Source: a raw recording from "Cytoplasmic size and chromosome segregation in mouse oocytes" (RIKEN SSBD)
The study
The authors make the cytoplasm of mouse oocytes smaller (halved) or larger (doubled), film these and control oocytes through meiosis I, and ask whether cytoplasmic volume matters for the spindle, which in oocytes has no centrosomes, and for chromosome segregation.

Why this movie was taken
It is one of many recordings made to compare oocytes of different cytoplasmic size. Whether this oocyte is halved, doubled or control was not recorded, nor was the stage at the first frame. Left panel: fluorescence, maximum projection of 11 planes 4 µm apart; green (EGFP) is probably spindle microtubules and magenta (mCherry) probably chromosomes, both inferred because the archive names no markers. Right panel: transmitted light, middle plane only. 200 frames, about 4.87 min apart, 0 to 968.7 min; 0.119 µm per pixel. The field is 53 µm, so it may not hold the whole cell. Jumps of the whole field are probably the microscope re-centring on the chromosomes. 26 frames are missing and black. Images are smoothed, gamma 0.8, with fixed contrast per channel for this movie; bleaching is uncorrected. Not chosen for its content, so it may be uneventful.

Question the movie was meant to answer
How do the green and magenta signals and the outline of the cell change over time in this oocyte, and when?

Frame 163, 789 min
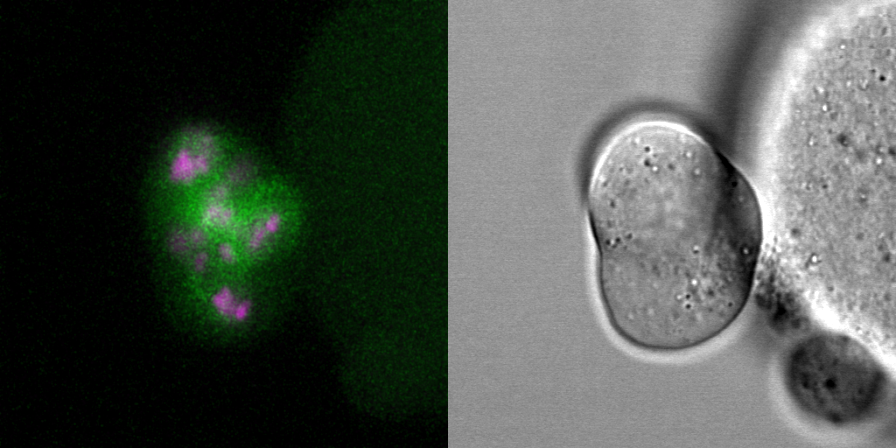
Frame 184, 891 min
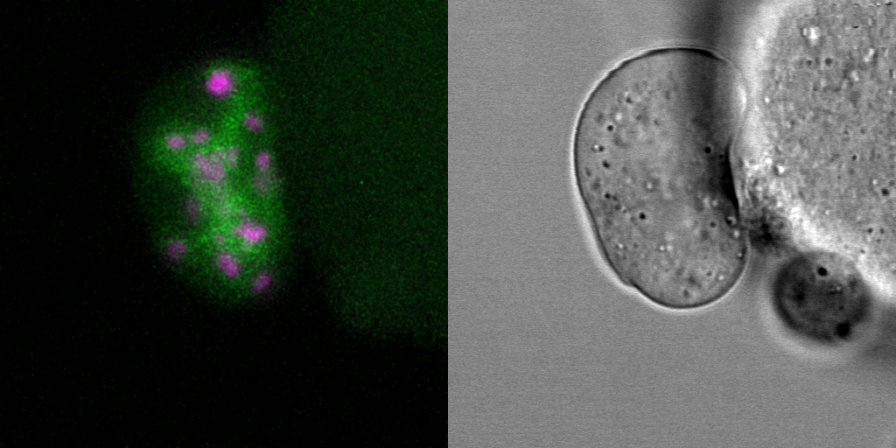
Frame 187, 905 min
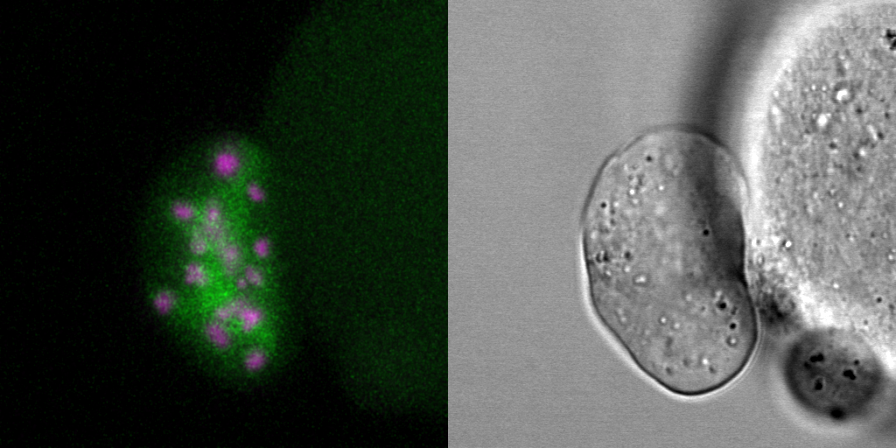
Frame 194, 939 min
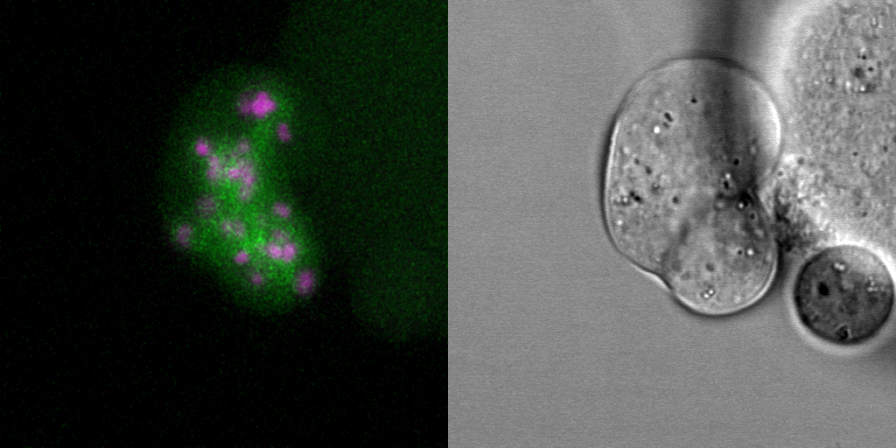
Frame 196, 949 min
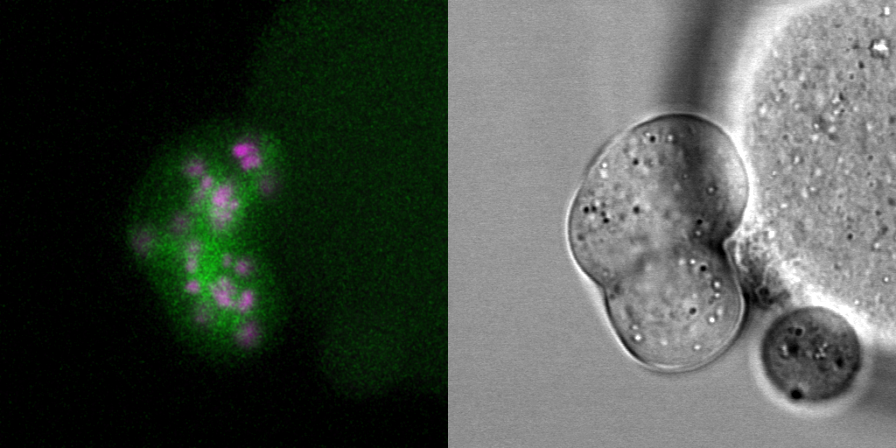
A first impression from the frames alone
Both constrictions use the same plane, ending at the polar body's attachment patch. Seen: at 798, 828 and 857 min, and again at 939, 949 and 969 min, the cleft or boundary meets the oocyte-facing side next to the same dark granular patch, although the furrow opened in between. The notes do not explain this repeated position. Inference: the furrow site could be fixed by adhesion, a mechanical dent, or a remnant of the old division site, rather than by the chromosomes. The patch's identity is unknown.

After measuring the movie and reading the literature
Polar body's pinch site shifts between constrictions
In one mouse egg the small budded-off cell pinches, relaxes and pinches again, but the egg-facing end of the pinch lies about 7 µm closer to the dark contact patch the second time, so the two pinches do not share one fixed site; what does place them is untested.

Two things come first. No label, z-stack or detached polar body is available, so what places the cleft cannot be tested here. And the mechanism I favoured, clefts lying in gaps between microtubule arms, failed a robustness check: following the cell edge, the green signal at the notch was unusually low at only one of three depths.

After meiosis I this oocyte carries a large polar body with scattered chromosomes and a distorted spindle. Late in the movie it pinches into two lobes, nearly smooths, and pinches again. The first reader proposed that both pinches end beside the same dark granular patch.

The repeated constriction is real, in one cell with two bouts. The shared position is not. In bout 1, 5 of 9 scored frames have no notch on the oocyte-facing side, including 798 min, which the reader cited; in the other 4 it is 12.9-15.3 µm from the patch. In bout 2, all 6 scored frames have a notch 6.0-7.9 µm away. The mean shift is 7.4 µm, and a second landmark, the small dark body, agrees without overlap. The outer end and the boundary angle also change within each bout.

About half of the shift is simple: the polar body's centroid slides 3.6 µm past the patch, leaving 3.8 µm relative to the polar body. Its long axis also turns early on. A furrow fixed on the polar body itself is therefore not excluded.

Evidence on the reader's side should be stated. In bout 2 the notch keeps its distance from the patch in 6 of 6 frames; the dent is there from frame 185 while the outer side smooths and re-cleaves; the tilt ranges of the two bouts overlap; and L20 shows dents beside a similar patch, by eye. Contact may help hold a local dent late on. Adhesion was not shown.

Could the imaging produce the result? The outline comes from one transmitted plane, refocused between frames, and the lobes overlap in depth at 164-166. Turning out of plane could add to the apparent shift. The fluorescence centroid and microtubule signal come from a maximum projection, which blurs depth. These limits weaken the size of the shift more than the absence of a notch in early in-focus frames.

The patch lies near where the midzone narrowed, but it cannot be followed continuously, so its identity is unknown. The nearest work opened, on ascidian midbody remnants, concerns second polar body emission from the egg. The source abstract is silent and the paper was not readable. The fixed-site claim should be dropped.

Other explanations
1. Patch adhesion or dent fixes both furrows (about 0.1); contact helps hold only the late dent (about 0.4, compatible with the best account). For: 6 of 6 bout-2 frames within 6.0-7.9 µm; L20 dents by eye. Against: bout 1, wandering outer end and angle.
2. Remnant of the old division site (about 0.05). For: dark material near the narrowing midzone at frames 105-116. Against: continuity lost when focus leaves (about frames 122-152), no marker, notch-patch distance not kept.
3. Furrow fixed on the polar body, which slides past the patch (about 0.25). For: sliding accounts for 3.6 of the 7.4 µm. Against: 3.8 µm remains relative to the centroid; but 'centroid' comes from a projection and the shape changes, so this is not excluded.
4. Microtubule gaps or arms set the cleft (about 0.1): fixed-window kymograph suggested it, edge-following test not robust.
5. Imaging geometry produces the shift (about 0.15): single transmitted plane, refocusing between frames, lobes overlapping in depth at 164-166, possible turning out of plane.

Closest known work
Nearest opened: PMC7760350 (passages), ascidian and mollusc: the second polar body forms at the first one's division site, midbody remnant proposed as cue (authors: correlative). Same: an old division site as a positional cue. Differs: emission from the egg, not re-constriction of a polar body. Nothing is left as new here, since the fixed site was not found.
PMC9016623 (opened, passages), Dictyostelium: unilateral furrows in aster-free spaces, some regress. Same: reversible, one-sided furrows. Differs: multinucleate anaphase cells; my microtubule test does not support the parallel.
PMC3179692 (opened, passages), mouse egg: unilateral furrow over the anaphase II midzone. Differs: egg, anaphase.
PMC10654508 (opened, passages), mouse midbody cap and remnant: relevant only to what the patch might be.
PMC7401816, PMC8065111 (not opened; abstracts): microtubules and polar cortex.

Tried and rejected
Fixed site relative to patch: rejected by two passes of landmarks and a second fiducial. Microtubule-gap mechanism: fixed-window kymograph looked positive; edge-following test with common-shift comparison was positive at one of three depths only, so dropped. Furrow fixed on the polar body: explains about half, not excluded. Patch identity from midzone overlay: continuity lost. Other movies: only L20 usable, by eye. Searches for repeated polar body constriction: no report seen in open abstracts; a check refused, quota spent.

